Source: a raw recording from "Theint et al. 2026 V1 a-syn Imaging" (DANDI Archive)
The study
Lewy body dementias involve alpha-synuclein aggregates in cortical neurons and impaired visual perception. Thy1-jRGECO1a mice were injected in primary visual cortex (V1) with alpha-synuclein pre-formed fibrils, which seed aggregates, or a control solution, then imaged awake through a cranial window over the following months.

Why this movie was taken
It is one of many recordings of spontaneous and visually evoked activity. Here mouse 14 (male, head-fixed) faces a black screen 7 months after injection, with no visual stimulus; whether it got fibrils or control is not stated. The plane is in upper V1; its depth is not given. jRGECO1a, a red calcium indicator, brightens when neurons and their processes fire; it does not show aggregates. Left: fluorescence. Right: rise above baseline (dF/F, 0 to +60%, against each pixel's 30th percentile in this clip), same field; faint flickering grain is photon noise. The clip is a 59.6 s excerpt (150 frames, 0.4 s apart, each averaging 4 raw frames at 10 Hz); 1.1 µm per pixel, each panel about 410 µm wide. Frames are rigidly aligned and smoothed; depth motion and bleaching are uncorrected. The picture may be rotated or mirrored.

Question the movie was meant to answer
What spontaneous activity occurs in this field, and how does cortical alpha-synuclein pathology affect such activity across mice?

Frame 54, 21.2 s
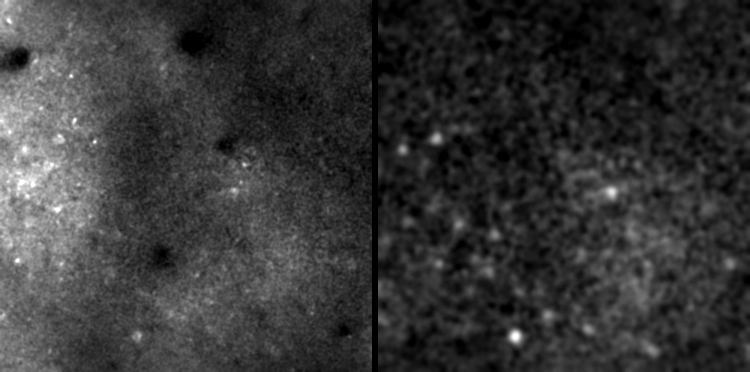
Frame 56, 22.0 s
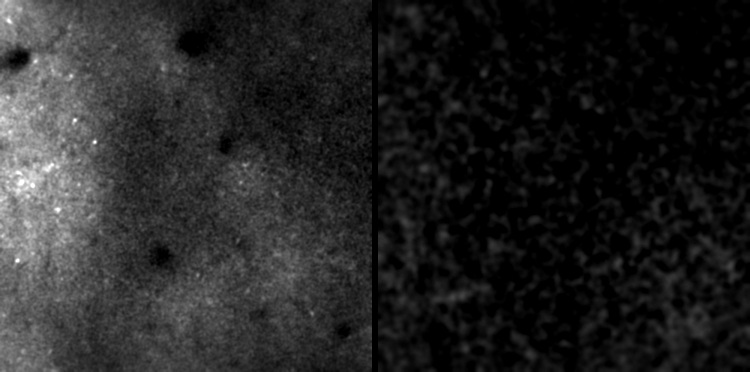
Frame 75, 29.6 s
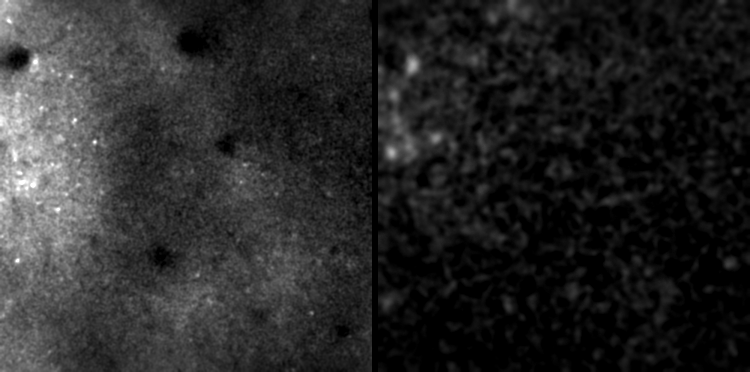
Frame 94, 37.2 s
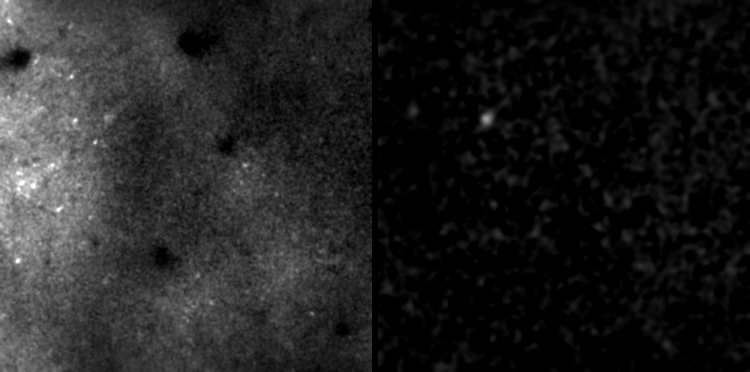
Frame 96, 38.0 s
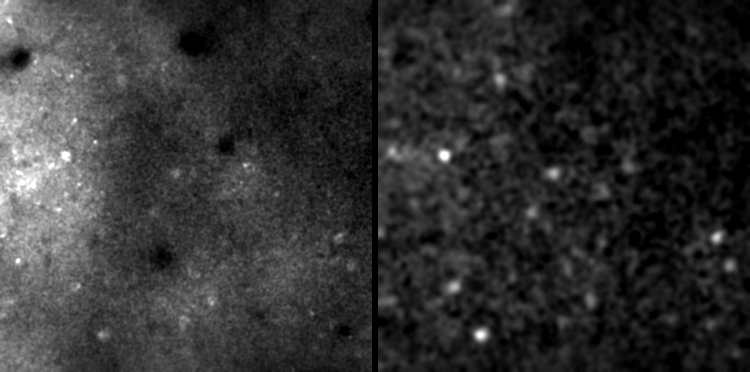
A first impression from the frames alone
The order of cell activity and neuropil differs between the two busiest episodes. Seen: after 21.2 s nearly all active cells dim by 21.6 s while neuropil stays about 8% raised. After 38.0 s neuropil is back at baseline by 38.4 s, yet cells stay active and a partly different set of at least seven is bright at 38.8 s, with one edge neuron persisting from 38.0 and strongest at 38.8 s. Inference: the first could be external input outlasting local spikes, the second a locally sustained sequence after input ended. These would be two kinds of spontaneous event hidden within similar cell counts.

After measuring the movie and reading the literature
Two brain-activity bursts: no evidence for two kinds
In one burst the background glow of nerve fibres outlasted the cells and in another the cells outlasted the glow, but over 57 activity peaks in four mice the timing scatters around zero, giving no support for two distinct kinds of event, although the tests were too weak to exclude them.

The test that would decide this claim, cell and neuropil timing at 10 Hz with input axons imaged, cannot be run on these clips, and the tests that can be run are weak. What follows shows lack of support, not disproof.

In awake visual cortex a few neurons fire at any moment against a diffuse glow from dendrites and axons, the neuropil. The first reader saw the two come apart in opposite ways: after 21.2 s cells faded while neuropil stayed raised; after 38.0 s neuropil fell while cells kept firing.

Both descriptions are largely right. At 21.2 and 21.6 s the field is 8.5 and 7.8 % above baseline while active cells fall from 8 to 4, then 0, although a looser threshold keeps 8. At 38.0 s it is 7.1 % up, then near zero for three frames while 9, 7 and 8 cells remain active. The right-edge neuron peaks at 38.8 s and others join late. Masking cells does not change the neuropil course. In this clip the glow is not detector or laser gain: stable puncta keep their contrast, whereas an imposed gain is detected. Depth motion may contribute. The episodes are not uniquely the busiest.

The two-kind reading is not supported. Over 57 activity peaks in five spontaneous clips from four mice, the cell-neuropil lag averages 0.01 frame, with no more spread than randomly time-shifted neuropil; across thresholds and masking the average is 0.01-0.13 frame. Of 32 separate busy moments, 8 resemble the first episode, 4 the second and 20 neither. Against my reading, mixture and joint tests would often miss planted classes, one strict variant leans toward opposition without significance, and a co-persistence trend I first saw did not hold.

Four-frame averaging and a 60 s excerpt could themselves produce an apparent one-frame order. Thy1-jRGECO1a loses half its signal in 110-180 ms, so abrupt steps between 0.4 s frames are unsurprising; the field typically moves 3 % per frame. Coherent neuropil loosely tied to stochastic cells is established in mouse V1 (PMC5519560). Calling neuropil external input is untested: it also contains local processes, and in barrel cortex synchrony is local rather than thalamic.

One real feature remains: the four frames from 38.0 s exceed shuffled clustering (p=0.011), although the clip's opening is as busy. Treatment is unknown, so nothing can be said about alpha-synuclein. The preprint could not be opened; the record says nothing of this.

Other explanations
1. Two real classes, external input outlasting spikes versus a local sequence after input ends (about 0.05). For: the two examples; the strictest variant leans that way (not significant). Against: lags centred on zero, 20 of 32 busy moments fit neither type. Neuropil mixes local dendrites and axons with long-range axons, so it cannot be read as external input (inference); no input was recorded.
2. Episode 2 is a genuinely sustained burst with recruitment and no special neuropil relation (compatible with the preferred account). For: p=0.011 for four-frame clustering. Against: f1-4 is as busy.
3. Gain or laser flicker (about 0.03 as main cause here). For: field-wide, proportional, one-frame jumps; in clip other2 puncta slope is 0.27, CI 0.06-0.53, so partial gain there is possible, and other6 and other5 were too imprecise to say. Against, in this clip: puncta test with synthetic gain control.
4. Depth motion as a substantial contributor (about 0.12). For: uncorrected; single-frame dips of about 10 % are spatially more uniform than rises (SD 0.019 vs 0.027); structural-template correlation tracks brightness in other3, other5 and other4 (rho -0.53, -0.35, -0.31), which activity could also cause. Against: weak in this clip (rho 0.17, p=0.04) and puncta contrast unchanged.
5. Sampling by the clip itself: four-frame averaging to 0.4 s can turn a sub-frame difference into an apparent one-frame order. Quite possible as a part; not testable without raw frames.

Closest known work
Nearest, PMC5519560 (opened, passages): in layer 2/3 mouse V1, neuropil is coherent over at least 200 um, neuropil-patch noise correlations far exceed cell-cell ones, shared input plus stochastic firing of cells is proposed, and neuropil is not simply the linear sum of nearby cells. Same: coherent neuropil loosely tied to cells, awake V1. Differs: visually driven, OGB/GCaMP6s, no per-event lag classes in passages read. Left as new: nothing established; only a null-leaning look at event-by-event order in spontaneous jRGECO1a data.
PMC5027246 (opened, passages): synchrony in barrel cortex layer 4 depends on recurrent cortical activity rather than thalamus. Same question of origin; other area, silencing and electrophysiology.
PMC6181368 (opened, passages): Thy1-jRGECO1a half-decay 110-180 ms; explains fast steps.
PMC8643497 (opened, passages): fibril-seeded mice, S1, increased spontaneous activity and whisking-related correlation; neuropil only a contamination correction.
PMC5955878 (opened, passages): V1 neurons and neuropil suppressed in stargazer seizures.
PMC6338468 (abstract only): striatal cholinergic neuropil activity precedes somata; same kind of lag, other tissue.
PMC2597736 (abstract only): thalamic triggering of UP states in slices.

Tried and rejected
Gaussian mixture on lags: one class preferred, but failed its positive control, so given little weight. Joint persistence test: moderate power; its apparent co-persistence trend was dropped because it vanished with separated events and masked neuropil. Gain artefact: rejected in the main clip, not in other2, other5 or other6. Vessel lumen as gain reference: not used, since the display floor clips dark vessels. Exceptional peak count: the main-clip maximum of 11 is within shuffled expectation (p=0.22). Episode 2 as pure noise: rejected by the 4-frame test (p=0.011). Active cells contaminating the neuropil measure: rejected by masking.

